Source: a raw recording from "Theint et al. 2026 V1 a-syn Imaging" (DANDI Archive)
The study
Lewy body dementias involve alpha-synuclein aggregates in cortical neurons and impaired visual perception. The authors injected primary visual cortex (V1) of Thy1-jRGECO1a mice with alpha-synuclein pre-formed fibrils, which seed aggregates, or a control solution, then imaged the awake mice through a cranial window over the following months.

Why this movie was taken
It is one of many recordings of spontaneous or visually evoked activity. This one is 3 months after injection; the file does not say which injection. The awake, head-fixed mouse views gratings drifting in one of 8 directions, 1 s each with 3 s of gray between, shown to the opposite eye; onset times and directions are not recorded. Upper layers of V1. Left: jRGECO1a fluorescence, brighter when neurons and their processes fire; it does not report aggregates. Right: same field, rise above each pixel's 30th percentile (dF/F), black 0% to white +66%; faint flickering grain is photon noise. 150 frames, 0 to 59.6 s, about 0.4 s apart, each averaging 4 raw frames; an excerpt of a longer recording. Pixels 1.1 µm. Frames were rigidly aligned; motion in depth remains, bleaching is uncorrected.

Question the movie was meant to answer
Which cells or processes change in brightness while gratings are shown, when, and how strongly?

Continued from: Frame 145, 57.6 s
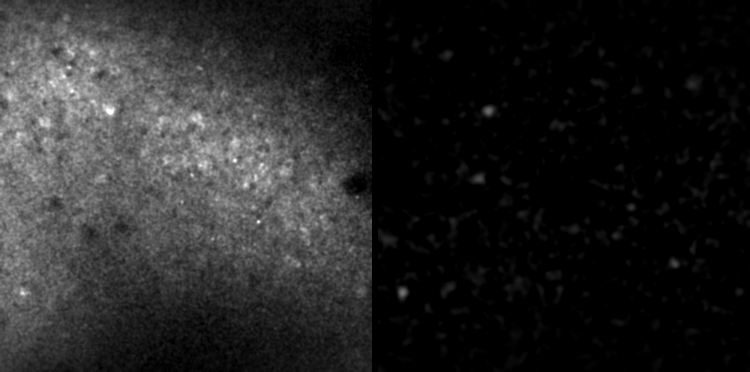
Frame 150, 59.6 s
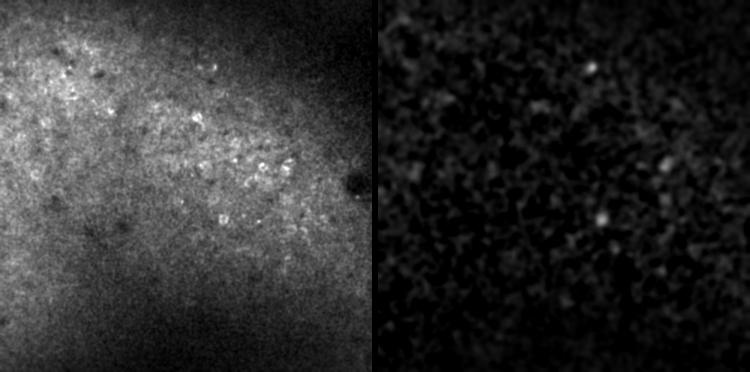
V1 passes through rapid, sparse bursts in separate neurons before neuropil begins a weak, field-wide lift as the excerpt ends. At 58.0 s a mid-field neuron and one below the dark gap become strongly raised within one sampling step. Both are dimmer at 58.4 s, and the mid-field cell is near baseline by 58.8 s, a staged decline that fits a brief burst tailing off. A soma near the edge away from the dark gap then peaks at 58.8 s and fades by 59.2 s. An upper neuron and a different mid-field neuron rise at 59.2 s and stay raised at 59.6 s, joined by one near the dark gap.

This last trio is the early set that also led at 7.6–8.0 and 27.6–28.0 s, with two of its members at 39.6–40.0 s: all whole multiples of 4 s from the present. Recurrence of the same three scattered cells is better explained by their firing to a grating than by a depth shift, and fine tissue structure does not change measurably here. They may share a preferred direction, or simply respond to many gratings.

The 58.0 and 58.8 s bursts fall between, so grating-driven and spontaneous firing are mixed, but the timing of recurrent cells now allows many of the former to be recognized.

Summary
Pyramidal neurons in upper V1 spike, calcium enters, and jRGECO1a brightens; in other Thy1-jRGECO1a mice, under anesthesia, it then halves in about 110–180 ms [PMC6181368]. Neuropil pools calcium from many dendrites and axons, so it reports shared activity more than single-cell firing.

Activity was sparse throughout. A few scattered somata rose at a time, usually for one to three 0.4 s frames, and the set kept changing but returned: the same cells fired at whole multiples of 4 s, many with or just before the neuropil rise and others 0.4–0.8 s later. Neuropil rose in short pulses, strongest at 7.6, 12.4, 25.2, 27.2, 35.6 and 43.2 s, with deep lows at 1.6, 20.4, 38.8, 44.8 and 52.4 s. Fine tissue structure drifted slowly, mainly between about 29 and 38 s, with a small step near 52 s, but most abrupt drops came without a structural change. Whole-field brightness was only about 2% lower on average in the second half, and bleaching is uncorrected.

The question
Largely, yes. About 60 of 295 active sites followed a 4.0 s cycle, against 0–4 at other cycle lengths. Three other grating recordings show the same 4 s rhythm; two recordings in front of a black screen, one from this mouse a month later, do not. Roughly half of the locked sites peak in an early window (near 3.6–4.0, 7.6–8.0, 27.6–28.0, 39.6–40.0 s), about a fifth just after (8.4, 16.4, 28.4, 36.4, 48.4 s), and the rest in mid-cycle. Responses were strong: many somata reached the +66% display limit. Most cells skipped many cycles, as direction-selective or variable cells would. Neuropil rises were broad and weak, about 5–15%, and only about a tenth of whole-field variance followed the 4 s cycle; similar fluctuations occur without gratings, so arousal or other internal input probably dominates them. Margins and a vessel shadow scale with the field, so part may be out-of-focus light or an optical change.

Firing at 4.4, 22.8, 34.4, 37.2, 49.6, 53.2 and 54.8 s fell outside the main windows and is probably mostly spontaneous. Exact onset and direction are not recorded, so tuning cannot be read. Nothing here indicates which injection was given.

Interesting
1. The same scattered cells fire together again. An upper, a mid-field and a near-gap neuron lead at 7.6–8.0, 27.6–28.0 and 59.2–59.6 s; two others pair at 8.4, 16.4, 28.4, 36.4 and 48.4 s. Recurrence is certain; shared tuning or connections is a guess. Test: align the full recording to grating direction and compare co-activity with shuffled trials.

2. Responses come in phases. Early cells give way to a second set within about 0.8 s, and some cells dip and then rise in mid-cycle, such as one at the edge far from the dark gap. The phases are well supported; reading them as grating, grating-end and gray-period responses is a guess. Test: record onsets and vary grating duration.

3. Neuropil and somata dissociate. The whole field swings far more irregularly than the locked cells, and lateral image shifts show no 4 s rhythm. Moderately sure of the pattern, unsure of the cause. Test: record pupil and running, and add a calcium-independent fluorophore.

